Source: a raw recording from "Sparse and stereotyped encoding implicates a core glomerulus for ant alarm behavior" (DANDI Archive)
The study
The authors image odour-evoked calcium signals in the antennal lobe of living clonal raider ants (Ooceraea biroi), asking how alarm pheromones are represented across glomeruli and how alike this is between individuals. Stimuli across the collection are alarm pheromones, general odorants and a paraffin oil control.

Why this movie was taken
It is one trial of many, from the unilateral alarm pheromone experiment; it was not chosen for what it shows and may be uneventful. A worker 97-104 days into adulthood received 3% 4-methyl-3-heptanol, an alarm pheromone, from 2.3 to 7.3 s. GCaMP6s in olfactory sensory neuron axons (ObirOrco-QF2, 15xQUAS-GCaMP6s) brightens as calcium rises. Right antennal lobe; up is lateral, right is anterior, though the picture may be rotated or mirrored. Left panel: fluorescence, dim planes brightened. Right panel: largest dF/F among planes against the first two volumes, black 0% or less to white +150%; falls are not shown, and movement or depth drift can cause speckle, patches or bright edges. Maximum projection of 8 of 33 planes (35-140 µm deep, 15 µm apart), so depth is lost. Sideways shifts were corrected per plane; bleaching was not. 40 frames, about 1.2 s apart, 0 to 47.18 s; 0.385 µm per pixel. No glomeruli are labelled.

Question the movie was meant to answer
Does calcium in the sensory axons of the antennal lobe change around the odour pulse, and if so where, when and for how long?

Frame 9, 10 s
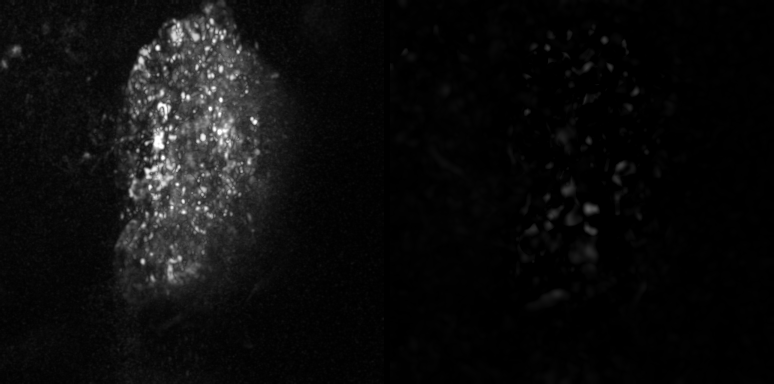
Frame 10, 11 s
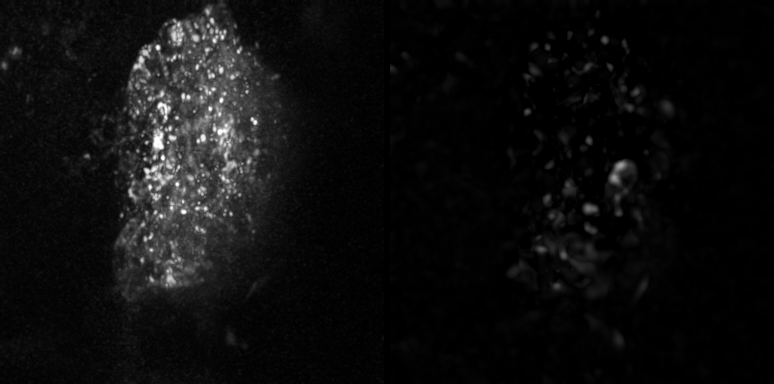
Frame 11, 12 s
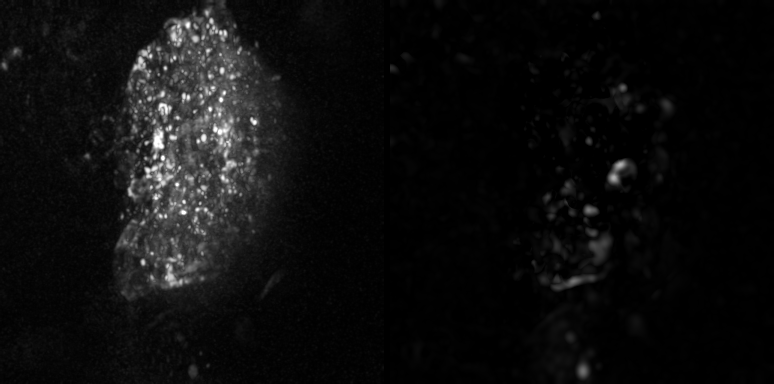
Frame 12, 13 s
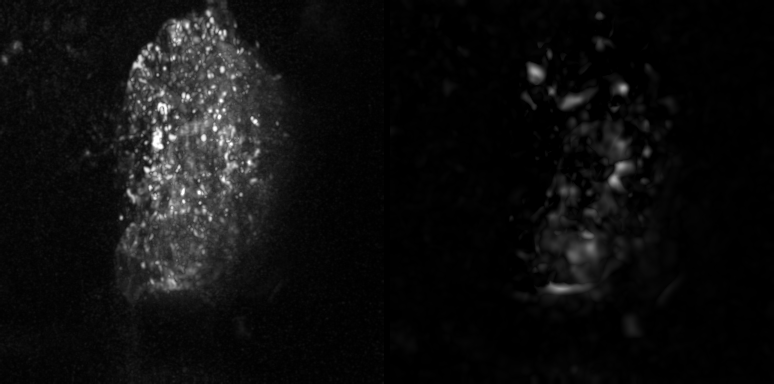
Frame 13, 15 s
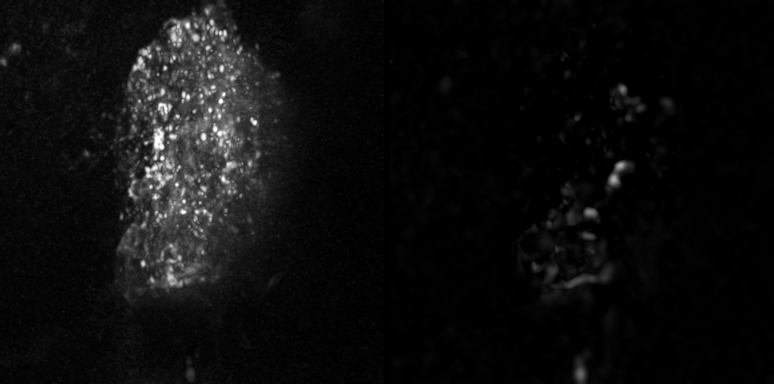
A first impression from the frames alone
One glomerulus-sized group of sensory terminals responds late and outlasts the 5 s alarm odour by about 30 s. Seen in frames: the first trace is at 8 to 10 s, with a jump at 11 s while nearby tissue is steady, a plateau to about 18 s and a fade by 40 s. Known: GCaMP6s decay is far shorter than this, so decay alone cannot explain it. Inference: odour may linger, receptor neurons may keep firing or respond at odour offset, or presynaptic calcium may clear slowly. A sustained signal could keep an alarm state going after a brief release. A repeat of this odour in the same worker showed no such rise, so a spontaneous event remains possible.

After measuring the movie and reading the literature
Late, lasting patch, seen in two trials of three
A small patch in one ant's smell centre brightened about 2 to 4 seconds after the nominal end of a 5-second alarm odour and faded over about half a minute; it also brightened to a related alarm odour but not when the first odour was repeated, so it is probably, not certainly, an ordinary odour response.

What could not be tested comes first. No oil or no-odour movie was available, planes could not be separated and odour was not measured at the antenna. The test that could be run, the same odour in the same ant, came out against.

The patch itself is real in this excerpt. Between 8.5 and 10.9 s it jumps from about 2% to over 50% in dF/F. In raw fluorescence, divided by its surround, it rises 26-36%, with half-rise at 10.9 s and half-fall at 27.8 s, more than any random place tried. It is about 9 by 6.5 µm and inside the anterior half rather than on the edge. It is one of six lasting patches in a timing-blind census of this movie; some start as late as 19-33 s, which odour does not easily explain.

Is it odour-driven? In this ant the site brightens in 2 of 3 trials. The ketone does it, from 6.0 s with half-fall at 15.7 s. The repeat of the alcohol does not, although a main-sized signal added to that movie is found at 94% of places. A response lying between the planes could still have been missed. All 3 other ants have a late, lasting anterior patch, but I picked these by late brightness, and two lie much nearer the anterior edge than in the main movie. They show that late, long brightening is common here, not that one glomerulus repeats across ants.

I put an odour-evoked response at about 68%, because the ketone finds the same site and because the group's companion paper expects this timing: baseline frames 1-5 'before calcium responses were typically detected', peak frames 9-14, area frames 6-40. The delay may be odour travel or slow axons; the tail may be lingering odour, sustained firing or slow calcium clearance. None of these is shown. GCaMP6s decay alone is too short, which is established knowledge.

Could processing have made it? The picture is a maximum projection of 8 of 33 planes with a two-volume baseline, and depth was not corrected. A shift in one plane could brighten a patch, and my stillness check uses the projection. Presence in fluorescence and at the same site with the ketone argue against this but do not exclude it.

The source paper is not openly readable. The nearest opened paper, PMC11265976, describes alarm glomeruli in this preparation, and its Figure 3C caption includes the 90-day recordings. Prolonged responses in receptor-neuron axons after checked sharp pulses are known in Drosophila (PMC5960692). What remains new is at most a longer tail to alcohol than to ketone at one site, from one trial each, with the alcohol repeat negative.

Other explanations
1. Spontaneous or trial-specific event not caused by odour: about 15%. For: repeat negative, no oil trial, late onset. Against: same site brightens to the ketone. The repeat may have missed the plane (15 µm spacing, displaced second volume, frames 1-2 correlate 0.74), which my implant test cannot exclude.
2. Depth drift or a single-plane shift: about 12%. For: the census finds patches starting at 19-33 s in this movie. Against: visible in fluorescence, onset between two similar frames, ketone match. The frame comparison is of projections and would miss a shift in one plane.
3. True offset-type response: about 5%. The main trial starts after nominal offset, but delayed arrival cannot be separated from offset; the ketone starts at 6.0 s, before offset.
Within 'long', lingering odour, sustained firing and slow calcium clearance are all untested. In the ketone trial one patch stays high to 47 s while this site falls by half at 15.7 s, so shared airborne odour alone needs different receptor sensitivities.

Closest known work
Nearest: PMC11265976 (opened): same lab, microscope method, indicator and odours; glomeruli PG_b, PG_a and G1-G4 respond to alarm pheromones; peak window frames 9-14, AUC frames 6-40; slower decline in PG_b to 3-hexanone in old ants. Differs: 48% in the figures; persistence to heptanol not discussed in the passages read. PMC5960692 (opened): Drosophila receptor-neuron axons show on, off and prolonged calcium responses, with near-rectangular pulses checked by photoionisation detector; differs in species, odours and indicator. PMC3226658 (abstract only): axon-terminal calcium relates to odour duration in Drosophila. PMC9941220 (abstract only): alarm pheromone and behaviour of this ant. Left as new: at most a longer tail for alcohol than ketone at one site, one trial each.

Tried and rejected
Whole-frame movement or splice at onset. Dimming as the source of the tail (ring normalisation keeps it). dF/F-only artefact (present in fluorescence). Mislocated patch in the repeat (±15 px search). My own earlier view that the repeat was merely weak evidence: rejected, since an added main-sized signal is detected at 94% of places. My own earlier view that the other ants show the same site: narrowed after the position test. A single isolated responder. PMC13733831 gave only a short text without adult data.

